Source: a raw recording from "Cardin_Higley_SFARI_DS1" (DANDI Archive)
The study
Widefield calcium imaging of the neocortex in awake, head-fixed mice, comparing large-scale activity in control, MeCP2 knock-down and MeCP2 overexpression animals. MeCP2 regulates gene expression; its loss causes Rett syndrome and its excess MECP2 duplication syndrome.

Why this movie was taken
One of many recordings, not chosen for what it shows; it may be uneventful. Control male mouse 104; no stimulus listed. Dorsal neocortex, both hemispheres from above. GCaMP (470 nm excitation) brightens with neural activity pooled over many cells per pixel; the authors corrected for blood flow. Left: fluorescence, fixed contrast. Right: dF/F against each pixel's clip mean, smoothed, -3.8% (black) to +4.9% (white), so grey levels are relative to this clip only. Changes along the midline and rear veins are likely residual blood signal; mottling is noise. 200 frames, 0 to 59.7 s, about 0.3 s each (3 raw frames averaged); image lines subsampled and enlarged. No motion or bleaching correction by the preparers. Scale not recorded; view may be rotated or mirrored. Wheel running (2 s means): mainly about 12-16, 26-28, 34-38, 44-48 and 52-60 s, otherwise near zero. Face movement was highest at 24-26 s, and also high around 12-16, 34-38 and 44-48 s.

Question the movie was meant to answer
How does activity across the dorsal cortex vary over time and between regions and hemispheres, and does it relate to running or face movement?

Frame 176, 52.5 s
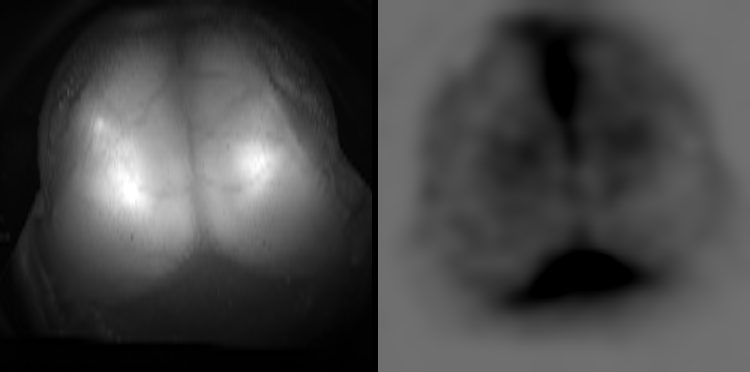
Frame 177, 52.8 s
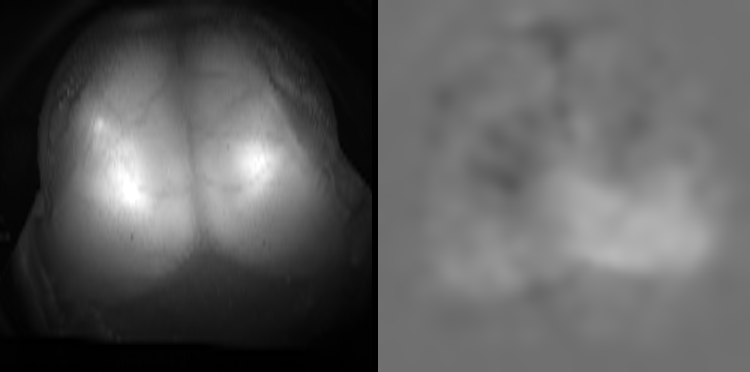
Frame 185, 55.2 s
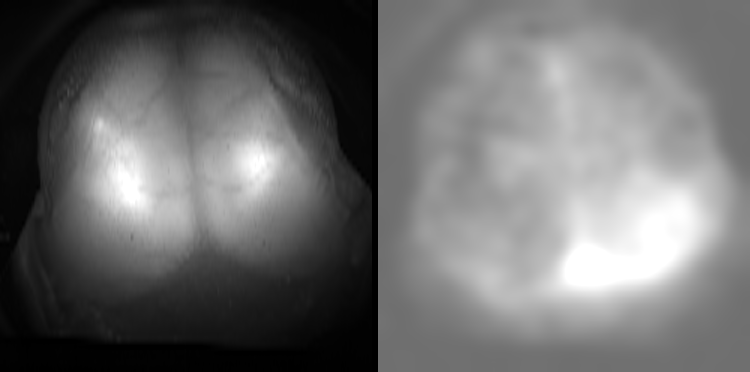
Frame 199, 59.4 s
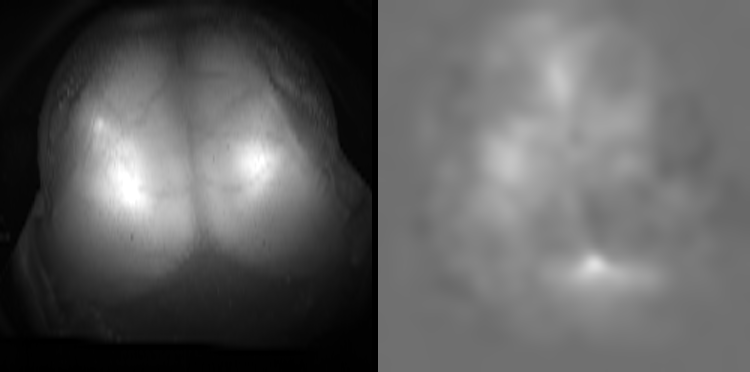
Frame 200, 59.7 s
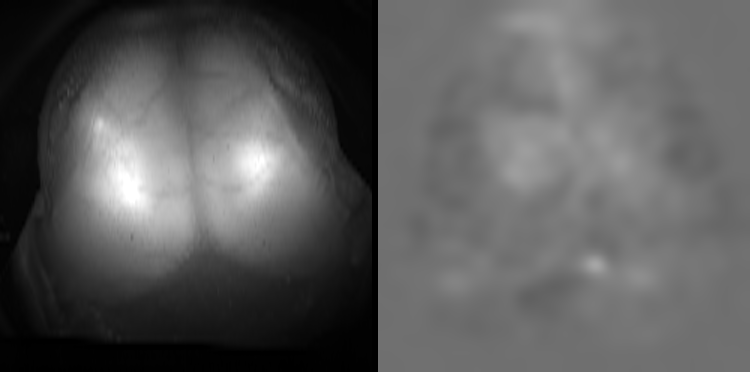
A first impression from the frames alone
A one-sided posterior burst moves forward and is followed by central activation, strongest in the other hemisphere. Within the last run, posterior cortex of one hemisphere reaches about 5% or more at 55.2 to 55.5 s against 2 to 3% opposite. By 56.1 s its focus lies clearly farther forward, and by 56.7 to 57.3 s the central patches stand out, stronger on the opposite side. Elsewhere in the clip the two hemispheres are tightly matched, so global arousal cannot explain this event. In inference, it could be a propagating sequence from visual through higher visual or parietal cortex to limb cortex, two independent inputs in succession, or an eye or whisker movement. The lateral part does not follow the vein flare and its forward part persists while the confluence fades, which favours firing.

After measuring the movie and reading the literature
A one-sided visual-area burst during a run
Once in a minute-long recording of a running mouse, the rear (probably visual) cortex of one brain hemisphere lit up much more than the other for about a second; its bright centre shifted forwards mainly because the rear part faded first, and the later glow in the opposite hemisphere was nothing special.

Untested first: no eye video, 405 nm channel, atlas or raw 10 Hz frames were available, so cause and area identity are inferred.

The burst is real: 1 clear event in 1 clip. In the last run, image-right posterior cortex climbs from about 1% at 54.6 s to about 5% at 55.2-55.5 s while its mirror stays at 2.0-2.5%. It is the only one of seven side differences above 1% in that region that also exceeds 1.5%. In-plane motion is 0.04 px or less, no frames repeat and far background is flat. The rear vein falls from 8.5 to 1.3% in one frame while posterolateral cortex barely changes, which favours firing; dim tissue beside the patch also rose.

Its centre shifts forwards, but the shift is modest evidence. At a 50% cut-off no surrogate of a fixed pattern plus real noise reaches it (0 of 167). At lower cut-offs, or without mirror subtraction, up to 15 of 165 do, and signal lost is three times signal gained. The rear mainly fades first. One fixed map explains at least 90% of the event, and onset differs by less than one frame. A travelling wave is not shown; averaging three raw frames could make a fast sequence or two patches look like a slow drift.

The opposite central patch is ordinary. Left excesses above 1% occur in ten frames of this clip, and its peak does not exceed earlier movement peaks. A posterior-then-opposite-central lag appears here but in 0 of 4 other movies.

Nor are the hemispheres otherwise tightly matched. At 1% the posterior region shows four right-sided and three left-sided events, six of seven in running bins that hold 36% of frames. The balance of sides counts against my first idea of a fixed one-sided scene. One of 4 testable other movies, another control mouse, has six events above 1.5%, one of them larger relative to its bilateral fluctuation; the same mouse's other session has none.

The best-supported reading, at about 0.5, is an eye movement or unequal visual input added to bilateral running activity. Nearest opened work, PMC6510533, already reports that monocular V1 is less bilateral than its neighbours and that one-sided stimuli add contralateral responses; visual stimuli recruit V1, lateral visual, frontal, then bilateral cortex; saccades excite V1 without retinal input. These were read in passages. What remains is one second-long running example. No source paper was found.

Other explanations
1. Internally generated one-sided event, with or without spread into posterior-parietal/barrel cortex. FOR: similar events in another control mouse; centroid shift beats a static null at high cut-offs. AGAINST: onset differences are below frame time, loss is three times gain, at least 90% of variance is one fixed map, and the smaller bursts at 56 and 119 did not shift (136 > 133 and 146 > 146; 177 > 178 did, 132 > 113, one weak frame). About 0.2.
2. Separate visual then whisker/limb inputs on the right. FOR: two fixed patches exchanging weight fit with 10% error; frame 188 is more lateral and anterior. AGAINST: territories overlap strongly. About 0.13.
3. Blood or vein signal. FOR: the confluence brightens at 185-186; blood correction of these frames cannot be verified. AGAINST: rises and falls in about 1 s; vein collapses at 187 while cortex persists. About 0.07.
4. Light leak or illumination. FOR: dim tissue beside and behind the patch rises, by 5.3% behind, as much as cortex. AGAINST: the vein contributes there, the pattern is structured, far background flat. About 0.04.
5. Motion: in-plane excluded; axial not tested. About 0.03.
6. Posterior burst drives the opposite central patch. FOR: excluding the event, right-posterior excess precedes left-central excess by 1.8 s (r 0.30; none of about 150 circular surrogates as large). AGAINST: lag chosen afterwards; absent in 4 of 4 other movies (p 0.48-1.0); at zero lag the two regions favour the SAME hemisphere (r -0.48). About 0.03.

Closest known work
Nearest: PMC6510533 (opened at passages): ongoing widefield activity is largely bilateral, least so in monocular V1 (and in M2 during the task); one-sided visual stimuli add contralateral V1 and higher-visual responses. Same: one-sided visual-area signal on a bilateral background. Differs: stationary wheel and task/stimulus trials. Left as new: only a single second-long example during running with a centroid shift, no stimulus listed.
PMC8324299 (opened at passages): visual stimulus gives contralateral VISp (47 ms), VISal (55 ms), MOs (98 ms), then bilateral activity before movement. Differs: about ten times faster, stimulus known, frontal rather than opposite limb cortex.
PMC9534749 (opened at passages): saccades drive V1, also with silenced retinas; about 3 per minute head-fixed. Differs: single units, about 100 ms windows.
PMC10506534 (opened at passages): saccade-responsive neurons in V1 and higher visual areas. Differs: cellular, not bilateral.
PMC9376099 (abstract only): visually evoked rostral waves from V1 at 30-50 Hz.
PMC5550430 (abstract only): V1 seizures start as standing waves; far larger, drug-induced.

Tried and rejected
Fixed same-side scene or light: my first reading was that bursts are always on the right; the count is 4 right, 3 left at 1% (5 and 5 at 0.8%), so it was dropped. Strict per-movie threshold as the only repeat test: it hid similar-sized events in rec_16170873. Forward shift as pure noise: rejected at 50 and 70% cut-offs for R-L, weak or not significant at some others. Latency map: gradients (R2 0.57-0.67) lie below one frame, so no wave speed is claimed. R-L from the left panel: peak pinned to a saturated spot. Lagged posterior-to-opposite-central link: 0 of 4 other movies.
Raw processing: each frame averages 3 raw frames, every fourth line was kept, and 5 px smoothing and clip-mean dF/F were applied. None of these would create a left-right difference, but averaging can turn separate patches or a fast sequence into an apparent slow drift, smoothing can merge patches, and the 0.2 minute before clip end was not chosen for the event. Display clipping saturates the right panel at 4.9%, flattening frames 185-186.

